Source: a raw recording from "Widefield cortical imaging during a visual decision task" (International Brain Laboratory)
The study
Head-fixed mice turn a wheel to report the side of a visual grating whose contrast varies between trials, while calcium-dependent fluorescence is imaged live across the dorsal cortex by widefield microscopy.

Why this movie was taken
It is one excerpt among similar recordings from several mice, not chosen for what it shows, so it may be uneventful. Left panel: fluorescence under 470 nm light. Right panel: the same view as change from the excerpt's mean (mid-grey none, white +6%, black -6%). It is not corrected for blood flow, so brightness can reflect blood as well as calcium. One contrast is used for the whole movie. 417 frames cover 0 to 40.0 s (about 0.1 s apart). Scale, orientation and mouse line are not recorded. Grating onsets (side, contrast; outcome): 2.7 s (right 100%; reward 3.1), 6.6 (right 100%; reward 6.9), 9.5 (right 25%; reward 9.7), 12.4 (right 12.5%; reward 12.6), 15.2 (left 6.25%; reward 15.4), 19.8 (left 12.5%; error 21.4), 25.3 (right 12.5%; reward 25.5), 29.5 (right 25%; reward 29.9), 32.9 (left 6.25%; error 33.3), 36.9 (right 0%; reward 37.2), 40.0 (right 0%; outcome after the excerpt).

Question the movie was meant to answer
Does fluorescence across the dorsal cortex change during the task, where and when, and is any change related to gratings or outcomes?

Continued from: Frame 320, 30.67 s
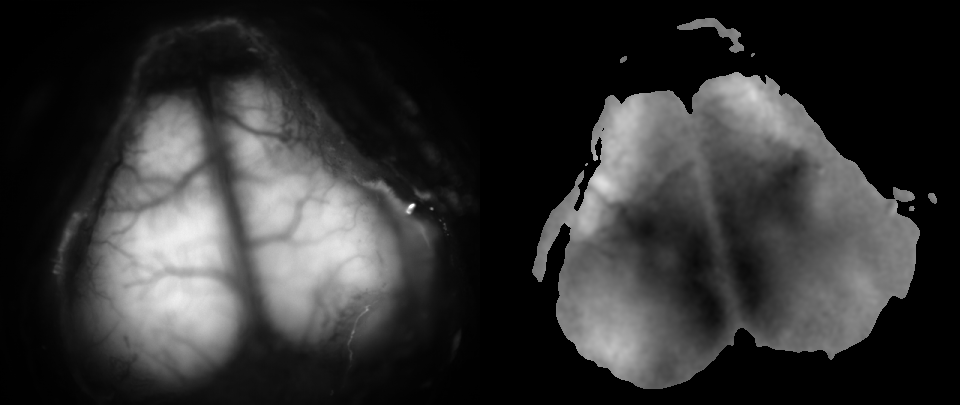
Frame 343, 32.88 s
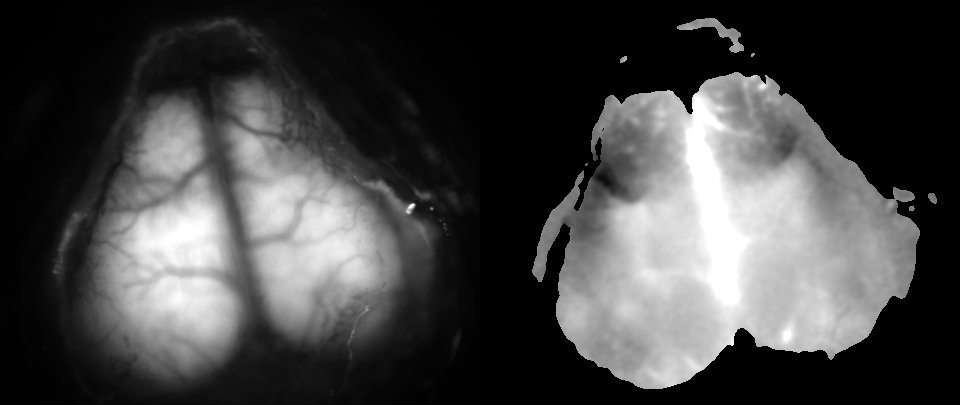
Somatomotor cortex runs again through the sequence seen after the 15.4 s reward: a broad medial trough, separate mid-lateral troughs, then reactivation. At 31.06 s, about 1.2 s after reward, both hemispheres are at the floor from somatomotor to probable retrosplenial and posterior cortex, while the frontolateral flanks stay higher. Medial tissue recovers by 31.44 s, leaving paired mid-lateral troughs that ease by 31.73 s. This regional order favours a brief drop in neuronal activity, with blood inflow possibly deepening it.

By 32.50 s one mid-lateral patch is strongly raised, its counterpart less so, and frontolateral cortex dims. Medial and posterior cortex are broadly bright by 32.88 s, essentially at the faint left grating and too early to be a response to it. Limb movement or arousal is a likelier driver. Somatomotor cortex thus meets this grating raised, so a trough just before onset, which I linked to quiet waiting, is not consistent.

The sinus flashes at 32.12 and 32.88 s but is narrower and dimmer between them, again indicating blood or brain movement.

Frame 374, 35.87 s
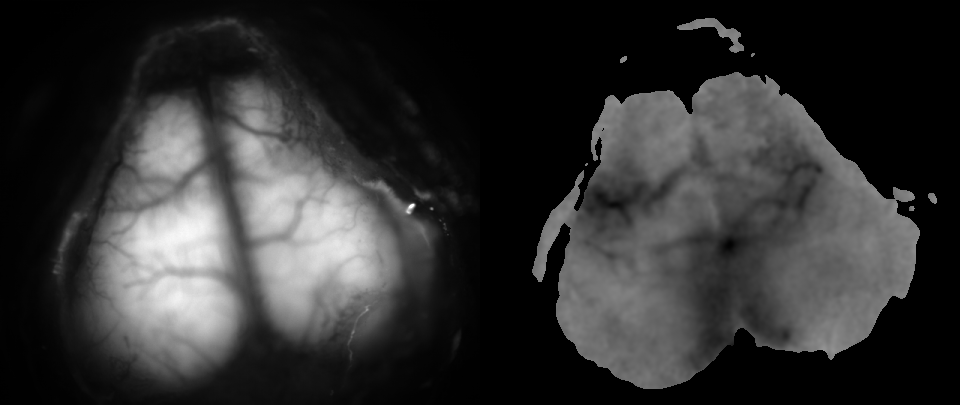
Somatomotor cortex surges around the second error, dips, rebounds, then winds down over about 2 s in all. By 33.37 s both mid-lateral patches exceed the ceiling, with medial and posterior cortex broadly raised. The error, at 33.3 s, is too recent to explain so large a rise, so the wheel movement and arousal are likelier drivers. Posterior cortex stays raised on both sides, giving no distinct one-sided response to the faint left grating.

Frontolateral cortex briefly joins, rising to nearly 3% at 33.46 s, then plunges to between -5 and -8% at 34.04 s, when the patches also fall back almost to their means. The patches alone recover: by 34.42 s one is at the ceiling again and its counterpart close behind, and both fade through 35.38 s. As after the first error, somatomotor activity thus continues while at least one frontolateral flank stays low. Absent licking could contribute, but the similar pattern around 28 s, after a reward, still argues against an error-specific response. The midline flash at 33.85 s again looks like blood or brain movement.

By 35.87 s most cortex is below its mean, with the darkest signal along draining veins and in probable retrosplenial cortex. The sharp vessel outlines suggest increased blood volume or motion, perhaps atop quieter neurons. The former patches are not the darkest areas, so inflow confined to recently active tissue does not explain it.

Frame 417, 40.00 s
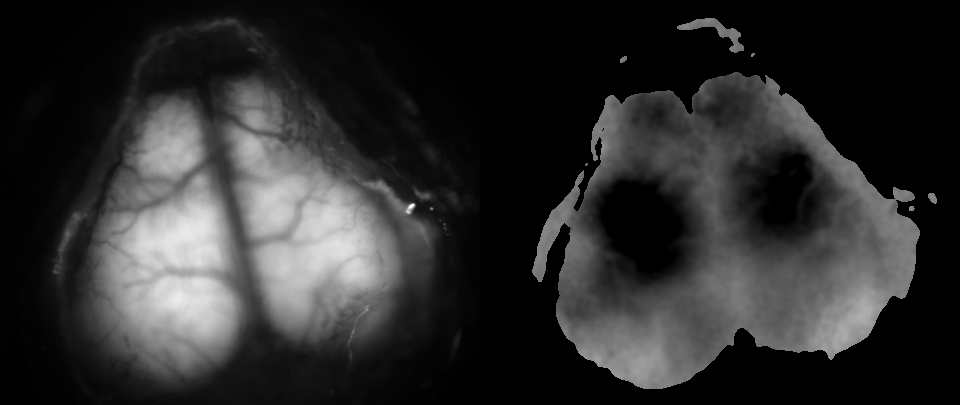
Somatomotor cortex runs through another trial cycle with no visible grating to drive it, since contrast was 0% at 36.9 s. By 36.54 s, before that onset, a trough at the floor joins both hemispheres from somatomotor to probable retrosplenial cortex, broader than the one at 25.38 s. The patches reach about -13% at onset, the deepest of the excerpt. Medial tissue recovers by 37.21 s, at reward, leaving paired mid-lateral troughs, and both frontolateral flanks rise above their means by 37.50 s. The lateral-high, medial-low pattern is clear at 37.88 s and largely resolves by 38.65 s, with one frontolateral flank outlasting the rest. One posterior pole sinks to about -8% near 38.4 s before recovering.

Behaviour or internal state, such as wheel turning, licking or arousal, is therefore the likelier driver. Medial and posterior cortex then brighten by 39.33 s while the mid-lateral patches stay dim, reaching the floor at 40.00 s, exactly at the next 0% onset. This again fits quiet waiting, though gratings at 2.7, 6.6, 19.8 and 32.9 s found these patches at or above their means. Repeated wide medial troughs may include quieter medial neurons, but the sinus falls about as far as the tissue in the deepest one, so uncorrected blood inflow probably deepens them.

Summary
Calcium entering active neurons brightens the indicator in dorsal cortex, while haemoglobin dims it, so each area's signal mixes neuronal activity with blood. Here the cortex moved between a few widespread, mostly bilateral states. Paired mid-lateral patches, probably somatomotor, changed most, from about +13% to -13% around their means. They surged before the first grating (1.44-2.21 s), between trials (5.00, 19.04, 28.85 s), and from just before each error (21.25-23.56, 33.37 s). They sank near 9.13, 15.00, 25.38, 36.92 and 40.00 s, shortly before or at grating onset. Frontolateral cortex rose around every rewarded response, usually while medial cortex then fell (3.75, 13.17, 25.96, 37.88 s). Medial cortex often recovered first, leaving paired mid-lateral troughs (13.56, 25.58, 31.44, 37.21 s). Regional, paired swings favour calcium. Midline flashes, with the sinus at +20% or more and nearby tissue gaining a few points (23.65 s), favour blood or brain movement. Wheel turning, licking, waiting and arousal are probable drivers, but none was recorded here.

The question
Yes for change and trial timing; only partly for cause. The clearest trial-linked change is frontal and frontolateral: in all eight rewarded trials it rose from the 0.4 s before the grating to the 0.5 s after reward, by about 6 points on average in frontolateral cortex, more than shifted event times predict. A frontal rise at this time also appears in excerpts from three other mice. It often starts before reward, occurs at 0% contrast and accompanies the wrong responses too, so response-related behaviour is likelier than grating or reward itself. Somatomotor troughs met about half the onsets, but the patches were raised at others (2.7, 6.6, 19.8, 32.9 s). After right gratings of 25% or more (2.7, 6.6, 9.5, 29.5 s), one posterior pole gained 2 to 4 points on the other within 0.4 s. It gained little or nothing after most other gratings. This hints at a one-sided visual response, but part of it is the other pole falling, the contrast difference weakens when larger posterior areas are compared, and four trials cannot establish it. Somatomotor signal was about 4% above its mean 0.5 to 1.5 s after both errors and between 1% and -6% after rewards, but it rose before each error and only two errors occurred, so no outcome effect is established. Few trials, missing behaviour and uncorrected blood limit attribution.

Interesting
First, paired mid-lateral troughs arrived shortly before several onsets (9.13, 15.00, 25.38, 36.92, 40.00 s). Somatomotor neurons may fall quiet while the mouse waits. I am moderately confident that calcium contributes, but less so about waiting, and the deepest troughs coincide with an equally dark sinus. Interleaved 405 nm correction and wheel and limb tracking, aligned over many trials, would test both.

Second, frontolateral cortex rose while medial cortex, probably including retrosplenial, fell, with reward (13.17 s), briefly before an error (20.19 s) and even before a grating (29.23 s). Response preparation or orofacial movement might engage one network as another quiets. The pattern recurs convincingly; its cause is uncertain. Face video, atlas registration and silencing frontolateral cortex could test this.

Third, medial tissue recovered before the mid-lateral patches after several troughs (13.56, 25.58, 31.44, 37.21 s). Regions might re-engage in sequence, or blood might clear at different rates. I am fairly sure of the order but not its origin. Blood-corrected imaging with electrodes in both regions would separate these.

